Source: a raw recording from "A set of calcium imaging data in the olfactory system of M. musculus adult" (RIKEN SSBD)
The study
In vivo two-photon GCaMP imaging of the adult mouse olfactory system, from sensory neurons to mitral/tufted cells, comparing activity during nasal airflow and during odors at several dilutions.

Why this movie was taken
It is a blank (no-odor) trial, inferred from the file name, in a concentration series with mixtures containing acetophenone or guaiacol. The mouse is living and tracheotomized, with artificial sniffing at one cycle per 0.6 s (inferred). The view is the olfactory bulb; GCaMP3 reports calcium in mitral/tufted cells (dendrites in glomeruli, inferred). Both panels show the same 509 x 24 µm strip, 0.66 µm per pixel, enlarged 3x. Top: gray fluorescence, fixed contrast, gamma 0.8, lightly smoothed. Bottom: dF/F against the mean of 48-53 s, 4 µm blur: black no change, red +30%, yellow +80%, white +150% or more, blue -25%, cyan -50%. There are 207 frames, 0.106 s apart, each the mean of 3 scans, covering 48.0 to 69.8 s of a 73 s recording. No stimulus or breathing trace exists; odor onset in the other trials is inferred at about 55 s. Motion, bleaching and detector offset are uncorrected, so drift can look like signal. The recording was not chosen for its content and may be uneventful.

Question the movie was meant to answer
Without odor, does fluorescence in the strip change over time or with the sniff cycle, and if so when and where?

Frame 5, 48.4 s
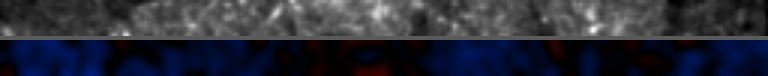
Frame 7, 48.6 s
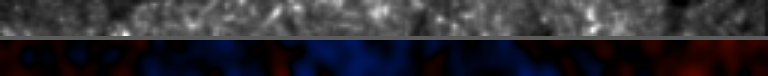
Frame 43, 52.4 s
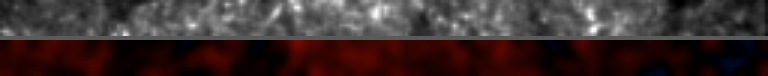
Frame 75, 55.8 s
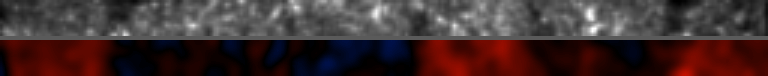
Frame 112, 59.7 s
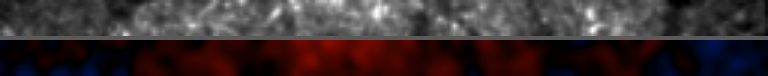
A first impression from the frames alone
Abrupt territory-specific calcium event in a presumed no-odor trial. Seen: at about 55.1-55.4 s four territories rise well above every earlier sniff peak (about 13-20% by the notes), while the putative glomerulus and its neighbour across the narrow border dip. The kymograph through the territory across the broader border shows the jump within a single sniff, with its largest peaks in the first three sniffs. The time matches the inferred odor onset of sibling trials. Inference: the odor valve still switches in the blank, so glomeruli may be answering a flow or pressure step, or trace odor. If so, this blank is not a neutral reference for the dilution series.

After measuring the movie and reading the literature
A "no-odor" trial still triggered the smell circuit
In one mouse trial labelled as having no odor, three of six smell-processing areas brightened within a single artificial sniff, at the moment when odor takes effect in four sister trials, so this "blank" was probably not stimulus-free; whether it carried a trace of smell or a change of airflow is untested.

The decisive tests could not be run: there is no second blank, no trial without valve switching, and no flow or vapor trace. What follows is one event in one blank from one mouse; its cause is inferred.

Mitral and tufted cells send dendrites into glomeruli, and in this tracheotomized mouse they follow the artificial sniff even without odor. Was the trial labelled blank truly neutral?

Seen: at about 55.1 s three of six territories leave their sniff rhythm within one sniff. On the bottom-panel scale the right end reaches 19.5% (earlier maximum 6.7%), the territory beyond the broader border 20.8% (10.8%), and the one before the broad gap 18.0% (5.4%). The left end is marginal, and the reported dip in the putative glomerulus is an ordinary sniff trough. The first reader's 13-20% was right; my larger first figures came from the contrast of the gray panel. Motion, clipping, repeated frames, averaging or a light change do not explain the jump; focus cannot be excluded.

Timing is the strongest clue. Four of four odor trials begin to respond at 54.8-55.3 s, and 0 of about 76 other sniffs carry such a joint event. The blank also has an ending: the putative glomerulus and its neighbour, raised for seconds, fall below baseline near 61.6 s, about one sniff after the same glomerulus falls in three of four odor trials. Against this, the fourth trial differs, the other territories show no clear ending, and the first 48 s of every trial are unseen. I infer that a stimulus switch reached the nose (about 87%).

Which stimulus is open. Trace odor or solvent vapor is my choice (about 50%): responses outlast the onset, undershoot afterwards, and the sniff period does not change. A flow or pressure step is a serious rival (about 30%): sniff amplitude grew modestly in four of six territories, and the territory before the broad gap fired at once for one sniff, whereas it responds about half a second later in four of four odor trials. In one of those trials it also showed a small rise before odor took effect. A puff plus trace odor fits too.

Nearest print: a mouse study attributes small transients without odor to incompletely cleared odorant (PMC6597857), while a rat study reports no response to blanks (PMC3027679). What remains new is small: a single blank with an odor-timed onset. The probable source paper could not be read. Practically, this trial should not serve as a no-stimulus baseline after 55 s.

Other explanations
1) Flow or pressure step at the valve (about 30%). For: immediate one-sniff T5 transient; modest sniff-amplitude growth in 4 of 6 territories. Against: no relation of jump to sniff amplitude (n = 6, weak test), unchanged period, T3 held about 5 s.
2) Puff plus trace odor together: fits both time courses, not separable, contained in the probabilities above.
3) Mislabelled or very weak odor trial (about 7%). Against: 1:8100 guaiacol drives T1 and T5 by 181-189 by sniff 2 (gray units), then deep suppression of T4 and T6; none of that here.
4) Spontaneous event or arousal at that moment (about 10%). For: single-territory transients occur (T1 before the event in the blank; T5 in trial 22 near 49.4 s; T5 in trial 20 at 54.9 s, before its odor response); 48 s of every trial unseen. Against: 0 of about 76 sniffs with a joint event.
5) Motion, focus, illumination or processing artefact (about 3%). Against: checks.

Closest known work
Nearest: PMC6597857 (opened at passages), mouse M/T two-photon imaging with artificial inhalation. Same: small transients without intended odor, put down to incompletely cleared odorant. Differs: they follow an odor pulse, not the onset of a blank. Left as new: one blank with a territory-specific onset at the time of odor.

PMC3027679 (opened at passages): rat, imposed airflow; no LFP or mitral response to the blank, the opposite result.

PMC12506969 (opened at passages): airflow drives calcium in bulbar GAD65 interneurons; deliberate flow, granule layer.

PMC7378796 (opened at passages): sniff-locking without odor; matched exchange flow and flushed lines. Same concern, no blank response shown there.

PMC9352350 (opened at passages): blank and solvent controls, washing against contamination. Same concern.

PMC8691435 (abstract only): clean-air pulses activate honeybee glomeruli; insect.

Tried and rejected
Rejected as causes: lateral motion, simulated shifts, duplicates and saturation, black clipping, global light change.
Rejected claims: T3 dip at onset; my own statement that peaks exceed 13-20% (gray-panel scaling); my first argument that airflow sensitivity clearly speaks against a flow step (no correlation, but n = 6, with T4 and T6 fitting a flow step).
Could the processing have made it? Frames are means of 3 scans, smoothed, cut to 48.0-69.8 s and referenced to 48-53 s. Averaging and smoothing cannot create a three-territory jump that spares T2; a changing baseline cannot make a jump within 0.2 s. The excerpt does limit the search for spontaneous events, and the slower fall near 61.6 s could include drift.
Failed: registration of trials 14 and 12 once odor changed the image, so their motion during odor is unmeasured; opening trial 16. Searches 10, 13, 22, 25 and 26 found no paper on blank-onset responses in mouse M/T glomeruli.

